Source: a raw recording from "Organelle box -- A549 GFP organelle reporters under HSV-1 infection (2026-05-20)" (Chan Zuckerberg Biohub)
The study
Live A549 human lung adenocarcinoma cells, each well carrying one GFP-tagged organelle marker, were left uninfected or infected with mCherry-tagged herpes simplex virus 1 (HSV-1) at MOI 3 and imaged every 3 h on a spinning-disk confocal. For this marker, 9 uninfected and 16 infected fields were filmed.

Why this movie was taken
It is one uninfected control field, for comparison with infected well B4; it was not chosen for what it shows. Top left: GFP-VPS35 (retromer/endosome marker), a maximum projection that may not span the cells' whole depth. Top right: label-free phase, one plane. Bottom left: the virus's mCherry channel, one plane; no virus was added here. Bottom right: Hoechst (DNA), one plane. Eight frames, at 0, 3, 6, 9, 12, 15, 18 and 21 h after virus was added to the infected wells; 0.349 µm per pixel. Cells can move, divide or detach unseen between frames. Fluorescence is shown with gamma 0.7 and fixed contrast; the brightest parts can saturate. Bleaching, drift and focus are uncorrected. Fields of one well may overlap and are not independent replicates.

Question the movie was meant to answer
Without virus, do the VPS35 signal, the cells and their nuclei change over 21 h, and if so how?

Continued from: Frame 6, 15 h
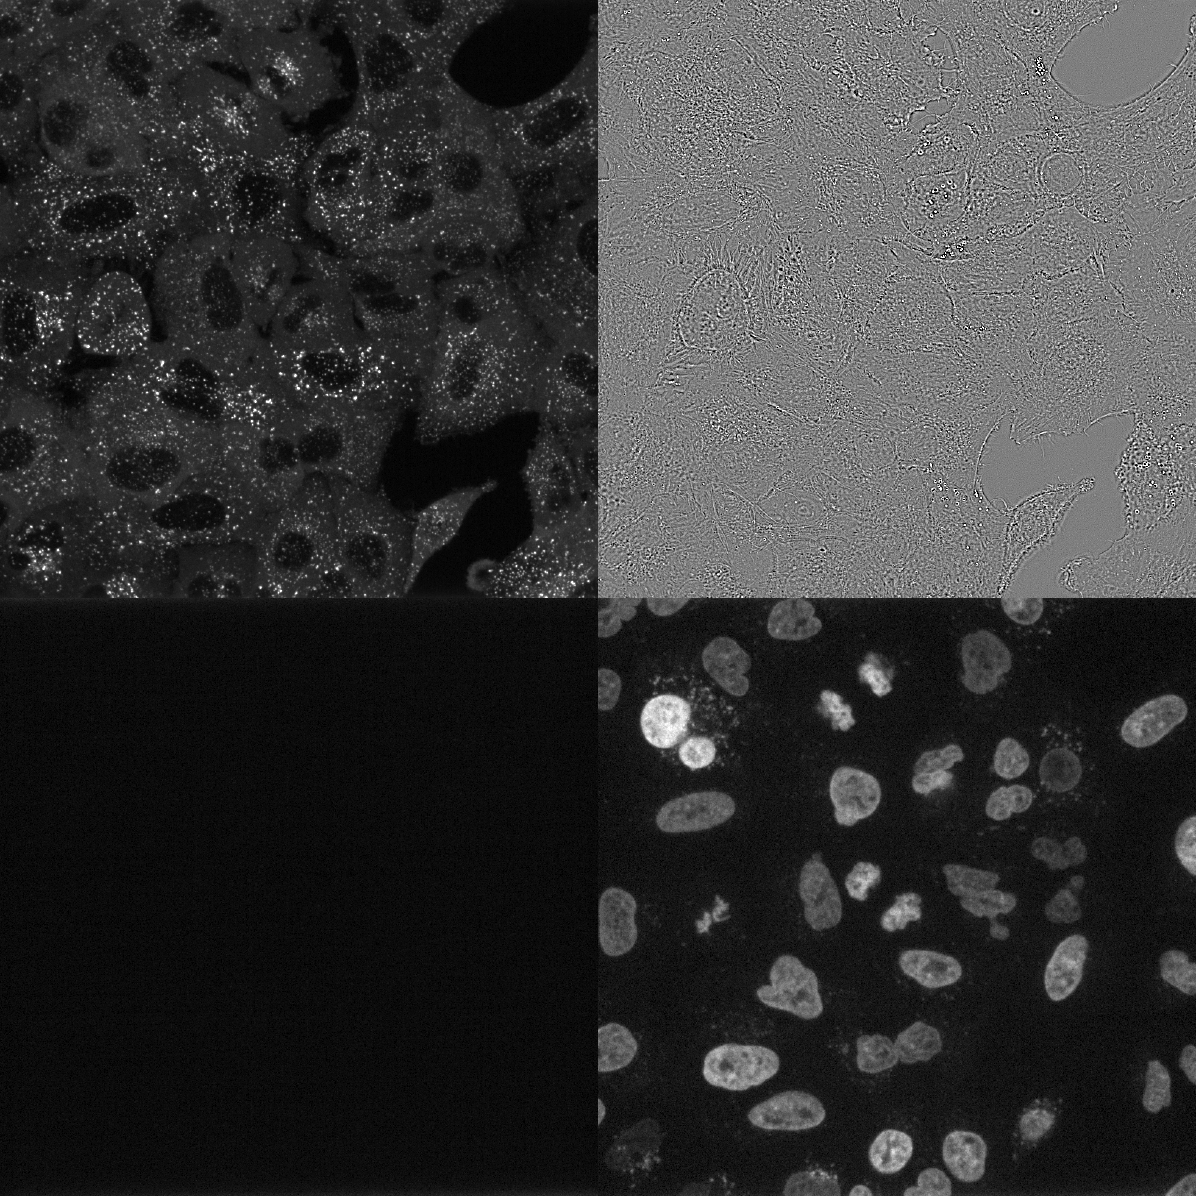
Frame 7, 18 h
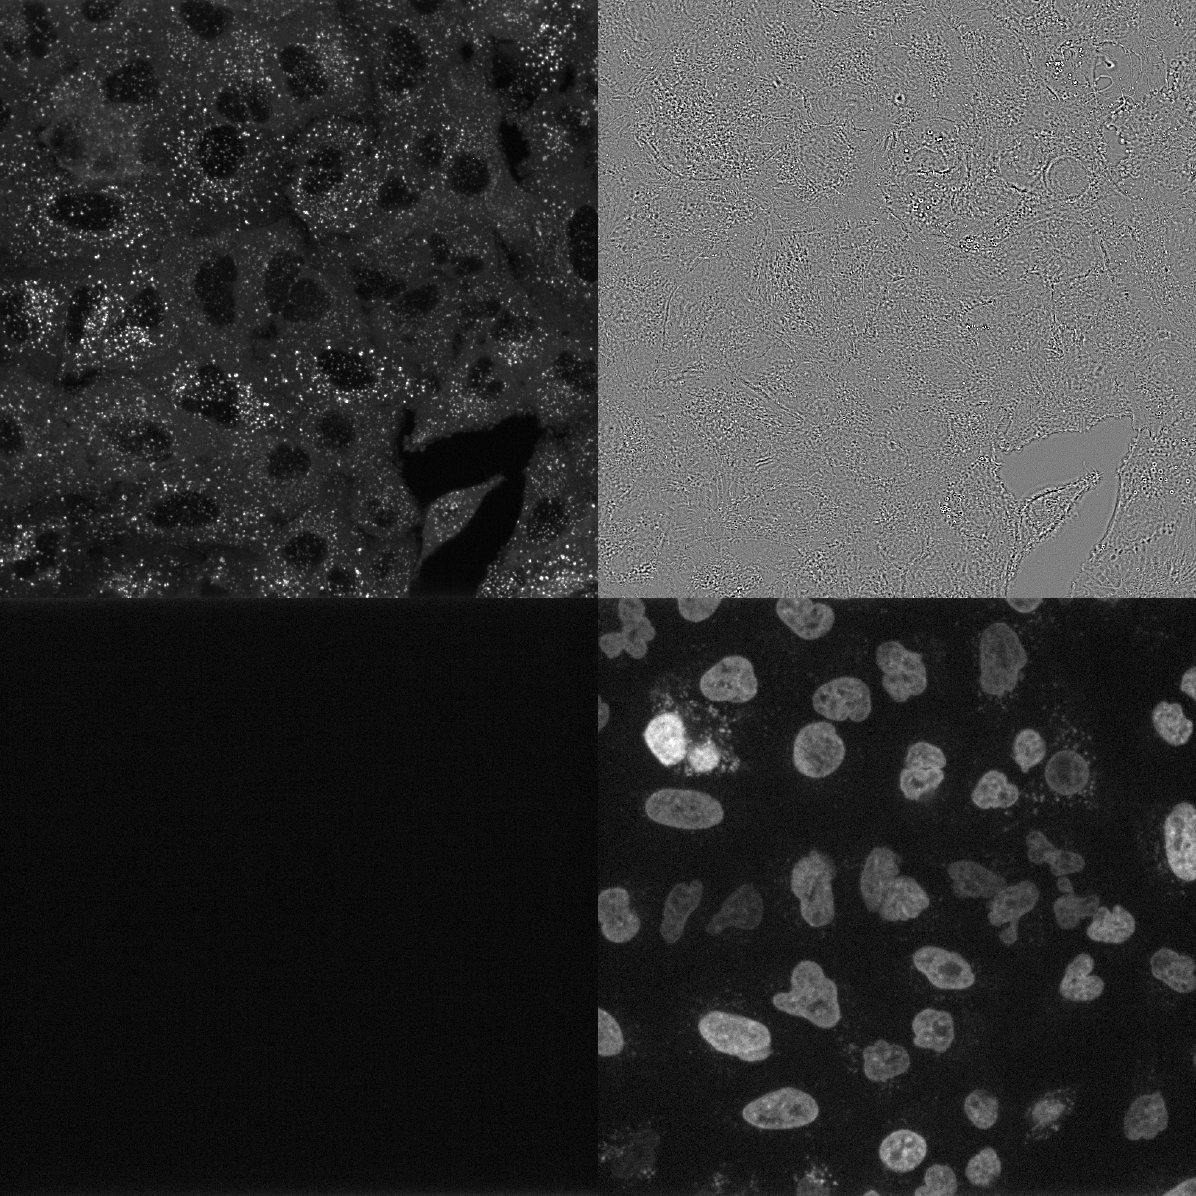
The mitoses caught at 15 h have run to completion, and this uninfected sheet holds more, smaller cells. Both telophase pairs have re-expanded into textured, lobed nuclei, as expected in early G1, and two dim nuclei replace the metaphase plate at the left. Retromer puncta crowd around and between those daughters. Beside the upper telophase pair the clusters have loosened, but a crowd still lies next to each daughter nucleus, much as one lay beside their mother's before division. Endosomes therefore appear to regain the interphase juxtanuclear arrangement rather than scatter. Two more nuclei, one above the lower gap and one near the bottom, have probably divided unseen, since each is replaced by two smaller ones. No mitotic figure is visible now.

The lobe on a neck persists on its daughter nucleus, so this misshapen form has lasted at least 3 h.

Spreading cells have reduced the large upper-right gap to a slit. The brightly Hoechst-stained cell at upper left is an exception: its nuclei have become irregular and their VPS35-free holes have blurred. They are smaller than at 15 h but within their earlier size range, so early death is only possible, and rounding or focus could explain the change. mCherry stays blank.

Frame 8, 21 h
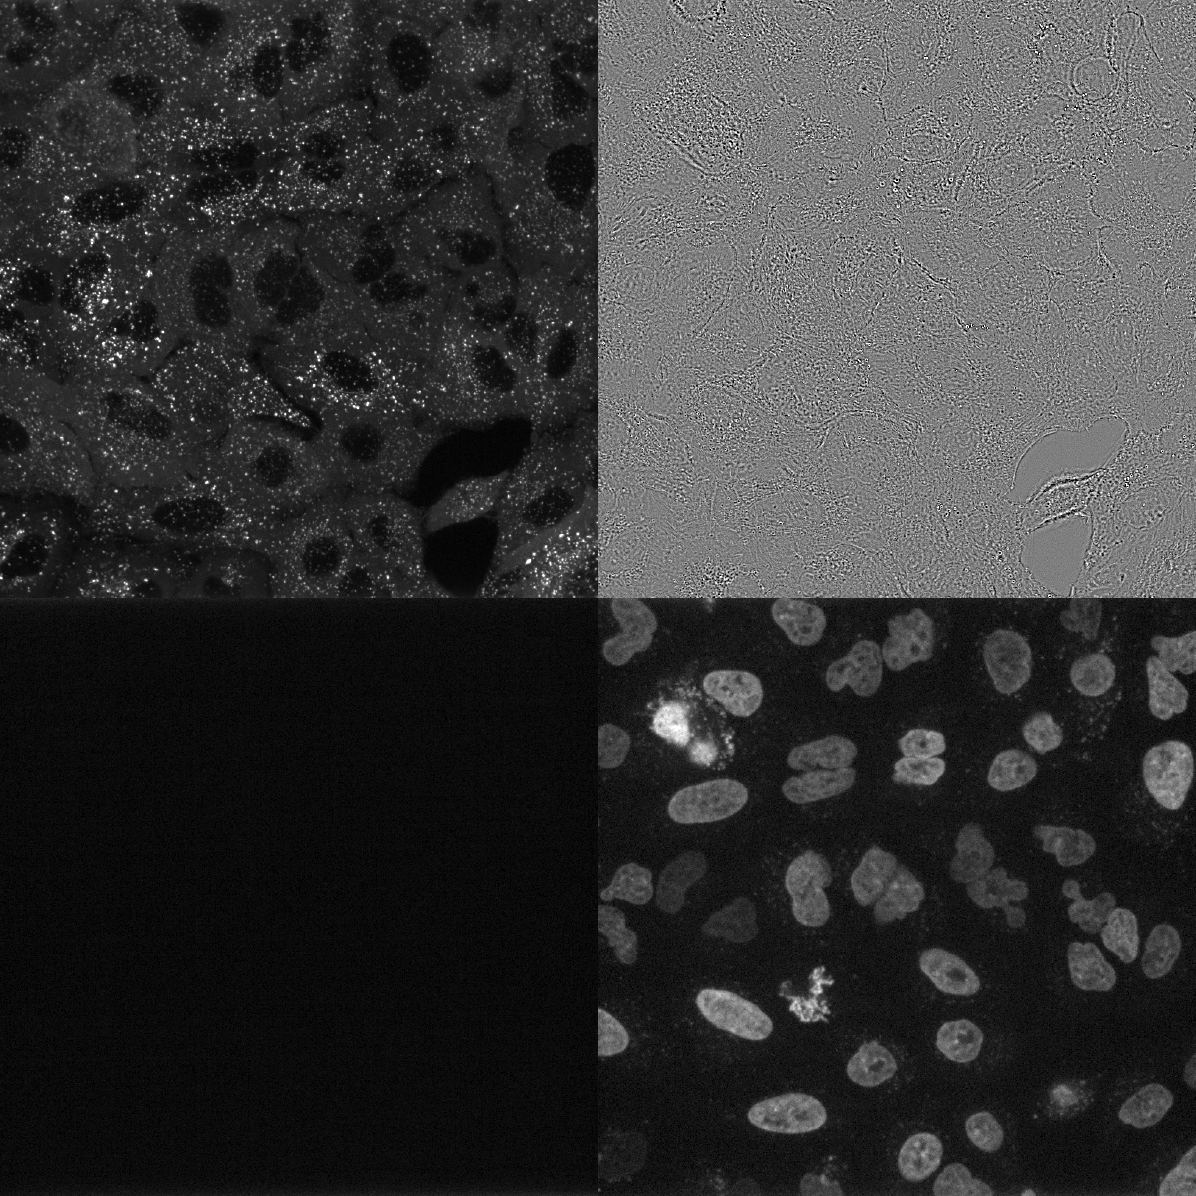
Another uninfected A549 cell has entered mitosis. Below the middle of the sheet, a three-lobed interphase nucleus has become a ragged tangle of condensed chromosomes, consistent with prometaphase before alignment. VPS35 haze now fills its former nuclear hole, as expected after nuclear envelope breakdown, while puncta remain and a slit beside it suggests rounding. Higher up, two elongated nuclei replace one round nucleus, probably after an unseen division, with retromer puncta flanking the pair on opposite sides.

Migration continues alongside: near the upper right, a cell's round nucleus has travelled about 35 µm, the nearby slit has closed, and the small spindle cell now bridges the lower gap, splitting it into two shrinking pockets.

The brightly stained, irregular nuclei have shrunk, the larger to about 130 µm², its smallest in the movie, but without clear fragmentation. Decline is more likely than before, though rounding or a focus change could contribute and death remains unproven. Over 21 h, then, the uninfected sheet became denser through spreading and division while retromer stayed largely punctate, and mCherry stayed blank.

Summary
From other work, retromer cycles between cytosol and endosomes; in these uninfected A549 cells the GFP-VPS35 signal fits this, as puncta over a dim haze. Microtubules and motors probably position the endosomes, while actin-driven protrusion spreads the cells. From 0 to 9 h the cells mainly spread and migrated, closing gaps between the sheet's parts and spreading retromer-rich clumps as cell ends advanced.

Paired daughter nuclei suggest division by 9 h, and the first mitotic figure, a metaphase-like plate in a rounded cell, appeared at 12 h. At 15 h, two telophase pairs and another plate were visible. Daughter nuclei had re-expanded by 18 h, and another cell was in prometaphase at 21 h. By eye, nuclei rose from about 35 to 50 (counting those cut by the field edge), through division and probably some migration into view. Cells and nuclei covered about 67% of the field at 0 h and 97% at 21 h, leaving only small pockets of bare substrate. Retromer stayed punctate throughout, so its endosomal recruitment tolerated growth, migration and mitosis.

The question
The movie answers the question largely. Cells and nuclei clearly changed without virus: the sheet became nearly continuous (0, 6, 12 and 21 h), and nuclei rounded, elongated, lobed or divided (especially 12, 15 and 21 h). Two other fields of this well also filled in and showed divisions. Retromer did not change wholesale: puncta and haze persisted in every frame, while clumps moved or loosened in individual cells. The signal did drift. Within cells the VPS35 haze fell by about a quarter, nearly all by 15 h (16–25% in the two other fields), while detectable puncta per cell area fell only about 10%. Bleaching, thinning as cells spread, or lower expression could each cause this; Hoechst also faded, by about 40%. In one infected field measured the same way, haze fell by nearly 60% and puncta per area by about 80% as mCherry rose, so the control drift is much smaller. The mCherry channel stayed flat here. Rounding, smaller nuclei, modest dimming and local VPS35 clustering alone are therefore not evidence of infection. These fields share one well and are not independent replicates.

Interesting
Retromer puncta crowded beside the upper cell's nucleus before division (9 and 12 h), beside each telophase mass at 15 h, and, more loosely, beside each daughter at 18 h, while a metaphase-like cell kept many puncta. A juxtanuclear endosome cluster may be shared between daughters, perhaps through the centrosomes. In other human cells RAB5 endosomes cluster at spindle poles as mitosis begins and then disperse [PMC6163544]; what happened here between 12 and 15 h was unseen. I am fairly sure of the crowding, but not the mechanism. Imaging every few minutes with centrosome and Rab7 markers, with and without brief dynein inhibition, would test it.

The 12 h plate was uneven, and its probable daughters were still lobed at 21 h, one with a lobe on a neck from 15 h. Misaligned chromosomes may leave lasting nuclear lobes. My confidence is moderate to low, since tracking has 3 h gaps and other nuclei are lobed, including those of a neighbour whose mitosis was unseen. H2B and lamin imaging could relate plate alignment to later shape.

The brightly Hoechst-stained upper-left cell carried two unequal nuclei, had mostly hazy VPS35, and did not visibly divide; its nuclei became irregular at 18 h and shrank by 21 h. It may be arrested, damaged or dying, but this is uncertain. Caspase, γH2AX and membrane-integrity markers, plus a Hoechst-free control, would help distinguish these.

